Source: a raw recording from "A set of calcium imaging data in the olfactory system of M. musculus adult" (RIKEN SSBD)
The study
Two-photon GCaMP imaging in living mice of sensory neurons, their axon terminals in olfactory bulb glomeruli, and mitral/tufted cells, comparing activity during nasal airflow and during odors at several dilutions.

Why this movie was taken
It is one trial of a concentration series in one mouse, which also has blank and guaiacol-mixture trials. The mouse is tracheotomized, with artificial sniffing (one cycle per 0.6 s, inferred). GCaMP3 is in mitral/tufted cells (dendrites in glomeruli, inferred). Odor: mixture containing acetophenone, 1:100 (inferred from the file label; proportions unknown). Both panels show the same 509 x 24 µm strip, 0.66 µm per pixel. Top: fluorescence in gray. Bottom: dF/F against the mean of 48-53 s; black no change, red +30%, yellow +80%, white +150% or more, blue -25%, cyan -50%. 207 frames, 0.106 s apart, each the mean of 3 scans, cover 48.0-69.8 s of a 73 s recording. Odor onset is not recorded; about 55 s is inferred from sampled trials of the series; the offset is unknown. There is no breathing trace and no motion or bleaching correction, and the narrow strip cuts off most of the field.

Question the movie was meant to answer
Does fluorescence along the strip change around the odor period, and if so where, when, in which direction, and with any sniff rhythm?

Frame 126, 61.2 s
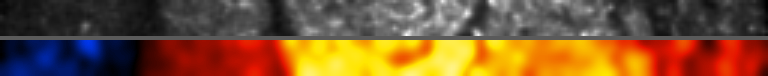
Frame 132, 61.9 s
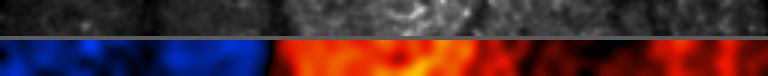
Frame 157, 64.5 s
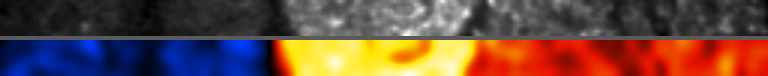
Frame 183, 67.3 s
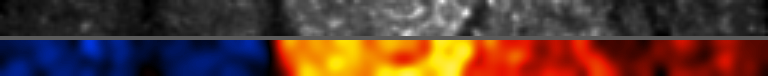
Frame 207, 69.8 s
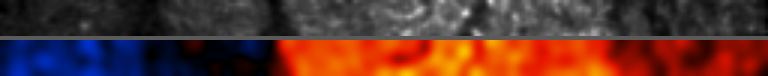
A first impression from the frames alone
The middle glomerulus misses about one sniff pulse near odor offset, restarts on the same sniff clock, then runs down over seconds. Frames: the mitral/tufted tufts are still high at 61.2 s, fall through 61.7 and 61.9 s, rise again at 62.3 s, and by 62.9 s are back near late-odor strength. The notes give pulses every 0.60 s before and after, a rise at 62.2-62.5 s, and crests then falling steadily to 54% by 69.2 s. A pulse due near 61.8 s is therefore absent while the following one is nearly full size and close to the expected phase. The notes say the far-right tufts crest at 61.5 s, so sniffing continued. Established: receptor adaptation, depolarization block in overdriven sensory neurons and residual odor are all known. Inference: a pause of about one cycle followed by an in-phase restart looks more like a switch (valve or flow transient, or escape from block or from an inhibitory burst) than simple clearance. The notes report no restart in three more dilute trials, which favors a dose-dependent overload.

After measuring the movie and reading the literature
Glomerulus pauses, then restarts after strong odor
In one trial in one mouse given a very strong odor, one cluster of nerve-cell branches in the smell center faded as the odor apparently ended, nearly skipped one sniff, and then pulsed again with every sniff for at least seven seconds; leftover odor is a likely but untested cause.

The cause is untested: there is no odor or valve record, no sensory-axon imaging and no second strong-odor trial. What is seen is one event: 1 of 1 strong trial, 1 of 6 regions, 0 of 3 dilute trials, 0 of 1 blank.

During the strong (1:100) odor the middle glomerulus ran down pulse by pulse, from +3.5 to +2.0 F0, and near 61 s it fell, as in the dilute trials, when the odor presumably stopped. The pulse due next was nearly lost (a bump of about 0.13). Between 62.2 and 62.5 s the signal rose from 0.8 to 2.4, then pulsed with each sniff to the end of the film, declining to about 1.1. The jump is nearly three times any ordinary odor pulse, simultaneous across the visible glomerulus, and without a matching jump in neighbors. Unsaturated pixels alone give the same values, and three-scan averaging could not create it. The far-right glomerulus pulsed throughout, so no sniff was skipped.

Two corrections to the first reading: the missing pulse is small rather than absent, and the restart lags the clock by about a tenth of a cycle. On the 0.600 s clock measured in the blank, the restarted pulses sit between the strong and dilute phases and reach the dilute phase by 66-68 s, though they pass beyond it at the end.

I infer that weak residual odor outlasted the stimulus and met overloaded sensory neurons. The left-middle glomerulus, suppressed by all 3 dilute odors but excited by the strong one, goes into suppression afterward and recovers as the middle one declines; after the dilute odors it is at baseline by 62 s. The right-hand glomeruli stay elevated late. The left glomerulus collapses during strong odor but not during 3 of 3 dilute odors.

Several measurements speak against this. The left glomerulus is suppressed, with a reduced air rhythm, after 3 of 3 dilute odors too, so post-excitation suppression needs no overload or residue. Far-right pulses outlast dilute odors as well. Left and right-middle, excited even at 1:8100, do not restart, so residual odor requires them to be refractory. A valve flush followed by weak odor fits the abruptness equally well. Lifting inhibition is not needed for the fall but is not excluded.

The reader's 'switch, dose-dependent overload' is therefore partly supported: the switch-like restart is measured, the dose link is 1 against 3, and overload is inferred. Post-odor activity lasting seconds (nearest: PMC13066794) and overload silencing (PMC7198493) are published. A near-silent sniff and sniff-locked restart in an odor-activated glomerulus was not found, but the source paper was unreadable. Deciding tests: an odor detector in the nasal flow, sensory-axon imaging, repeated 1:100 trials, and a clean-air flush at offset.

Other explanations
1. Delivery event (valve transient: clean gap, then weak back-flow), about 25%; overlaps residual odor. For: abrupt, one sniff. Against: a full second puff should make right-middle (+1.2 at 1:8100), left and left-middle jump at 62.3 s; 0 of 3 do, unless refractory. A weak puff is not excluded.
2. Release of sensory neurons from depolarization block as the main cause, about 15%. For: run-down of 2 glomeruli (middle, left) during odor. Against: the middle one still pulsed at 60-61 s, and release should raise the signal as odor falls, not first drop it. Needs axon imaging.
3. Bulb-circuit off-response or lifting inhibition, about 15%. For: off-responses are known; post-odor suppression is present in this field in 3 of 3 dilute trials (left). Against: the middle fall is no faster than in a dilute trial (61.36-61.89 s: to 53%, against 36% in Acp 1:8100), so extra inhibition is not needed, though it is not excluded, since a small pulse lies in that window; 12 sniff-locked crests suggest continued input.
4. Imaging or processing artefact, under 2%.
5. Skipped artificial sniff, under 3%: far-right pulses through the gap.

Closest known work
- PMC13066794 (opened in passages), nearest: mouse bulb glomeruli and locust neurons show OFF responses anticorrelated with ON, lasting seconds. Same: persistent, glomerulus-specific post-odor activity. Differs: there ON-active units are suppressed after odor; here an ON-active glomerulus restarts. It says concentration and mixtures remain untested. Left as new: the near-silent sniff followed by a sniff-locked restart in an ON-active glomerulus, seen once.
- PMC7198493 (opened in passages): OMP-knockout sensory neurons burst then fall silent from sustained depolarization; hyperpolarization restores firing. Differs: mutant cells, no bulb imaging, no odor-offset restart in the passages read.
- PMC3578271 (opened in passages): OFF responses in 3% of responding juxtaglomerular cells and 2% of glomerular regions. Differs: off transients; no sniff-locked restart seen.
- PMC6397952 (opened in passages): some mitral/tufted cells signal sniff-to-sniff concentration steps.
- PMC8059884 (opened in passages): glutamate input and mitral/tufted calcium covary; some responses return slowly after offset.
- PMC5960692 (opened in passages): fly sensory axons show on, off and prolonged classes.
- PMC5719977, PMC11908152, PMC5890244 (searched within): no such event in the passages returned.
- PMC4585128 (abstract only): habituation reflects reduced peripheral input.

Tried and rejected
- Motion, splice, saturation, detector or laser step: rejected.
- Skipped ventilator cycle: rejected.
- Wholly absent pulse: corrected, a small one at 61.99 s.
- Restart exactly on the old clock: corrected, lag 0.07-0.21 cycle on the 0.600 s clock. My earlier 0.15-0.36 range used a 0.595 s period fitted to odor crests, and my earlier phase comparison used 0.603 s, which makes phases drift; both are replaced by a check.
- Left air-rhythm loss as overload-specific evidence: weakened, it also drops to 0.29-0.34 of baseline after 3 of 3 dilute odors.
- Traveling or subregional restart: rejected, 13 of 13 segments simultaneous.
- Another strong-odor file: not in the list.
- The tau fit of 2.5 s for 1:100 is meaningless because the small pulse lies in its window; deconvolution assumed 0.5 s and was used only qualitatively.

